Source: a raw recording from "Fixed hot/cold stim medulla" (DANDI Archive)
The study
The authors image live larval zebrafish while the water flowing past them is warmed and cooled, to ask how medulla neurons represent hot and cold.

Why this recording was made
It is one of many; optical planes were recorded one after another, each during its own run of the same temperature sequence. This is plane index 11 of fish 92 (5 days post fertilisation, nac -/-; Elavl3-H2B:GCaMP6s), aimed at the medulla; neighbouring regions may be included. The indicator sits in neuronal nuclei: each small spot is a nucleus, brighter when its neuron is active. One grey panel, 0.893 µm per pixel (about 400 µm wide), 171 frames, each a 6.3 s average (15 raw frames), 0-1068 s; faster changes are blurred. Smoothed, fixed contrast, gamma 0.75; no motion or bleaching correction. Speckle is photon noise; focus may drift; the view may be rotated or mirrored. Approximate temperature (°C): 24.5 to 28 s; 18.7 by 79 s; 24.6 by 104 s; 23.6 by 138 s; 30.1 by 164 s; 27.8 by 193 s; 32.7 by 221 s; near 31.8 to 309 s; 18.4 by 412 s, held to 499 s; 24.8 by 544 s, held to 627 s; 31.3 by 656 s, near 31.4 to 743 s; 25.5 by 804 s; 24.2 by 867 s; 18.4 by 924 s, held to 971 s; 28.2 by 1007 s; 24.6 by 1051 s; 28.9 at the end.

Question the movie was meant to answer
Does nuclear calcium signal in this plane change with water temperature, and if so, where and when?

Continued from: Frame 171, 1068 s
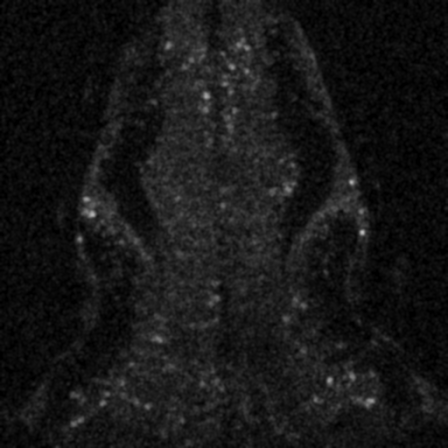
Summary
Temperature signals probably enter the larval hindbrain through cranial sensory neurons, and neurons here turn them into transient and sustained activity, reported by nuclear GCaMP6s. Cooling dominates. Neurons in the medulla, wide hindbrain, broad-end flanks and presumed ganglia were recruited at 31-75 s, 339-415 s and 873-924 s, and more weakly, mainly in the medulla, at 766-792 s. Recruitment could begin in warm or mild water (339, 766 s), so these cells follow cooling or recent history as well as absolute cold. The second deep cooling, from about 32 °C, produced nearly twice the overall rise of the first and third, which began near 24 °C and ended equally cold; its greater size, longer duration or recent warmth could explain this. During holds near 18.4 °C many neurons faded (415-477, 924-961 s), more gently in the second hold, while paired midline columns and some ganglion cells persisted. Rewarming silenced much of the population within 10-20 s (503-515, 974-980 s), when still cold enough to have recruited neurons during cooling; this suggests withdrawn drive or active inhibition. Small groups at the wide hindbrain's lateral margins signalled through both hot holds (214-314, 653-735 s). In this plane heat engaged far fewer neurons than cold; a neighbouring plane of the same fish shows more warm-associated cells.

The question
Partly answered: nuclear calcium clearly changes with temperature across many regions, but single-cell tuning is not resolved. Cold recruitment is well supported: it repeats in all three deep coolings, in three other planes of this fish and in another fish. Fading at constant cold, with the tissue nearly still, shows adaptation or cooling-driven firing, and the persisting columns are candidates for sustained cold, although they were also active near 24.5 °C before the first cooling. A direct cold effect on the indicator is probably small, since dim background tissue was back at baseline by 496 s in equally cold water. The main limit is movement: the tissue slides along the body axis by about 8 µm in step with temperature, so hot, mild and cold frames may sample different depths. Warm signalling is therefore weaker evidence; a burst of new cells at 214 s coincided with the largest single-step change in tissue pattern and did not recur in the second heating. Slow nuclear calcium blurs timing, swimming was not measured, and the brightest nuclei saturate near 415 s.

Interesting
1. Recruitment steepened between about 20.5 and 19 °C in all three deep coolings (63-75, 396-408, 905-917 s), over two or three frames rather than in one jump. This could be a network threshold for cold, integration, or cold-triggered swimming or arousal. A deeper plane of this fish shows it in the second cooling, but another fish rises more evenly. Moderate confidence in the repeat, low in its cause. Test with small temperature steps, faster imaging and tail recording.

2. A compact group between the presumed ganglia responded in all three deep coolings (75, 415, 924 s) about twice as strongly on one side of the midline, and faded in both later holds. Its timing matched its neighbours within about one frame. It may receive asymmetric cold input, although a tilted plane could weaken its partner. Moderate confidence in recurrence, low in asymmetry. Test with volumetric imaging in several fish.

3. One recognisable cluster across the narrow medulla was active whenever the water was mild and not warming quickly (13-63, 113-138, 540-628, 854-892, 1005-1055 s), and faded in deep cold and during warming (138-151, 628-653, 1055-1068 s). Because it was active before any deep cold and also after heat, rebound from cold is unlikely. It could be tuned to mild temperatures and suppressed by warming, or it could lie in a depth seen only then. Moderate confidence in the pattern, low in the cause. Test with depth-corrected imaging, long neutral holds and inhibitory blockade.

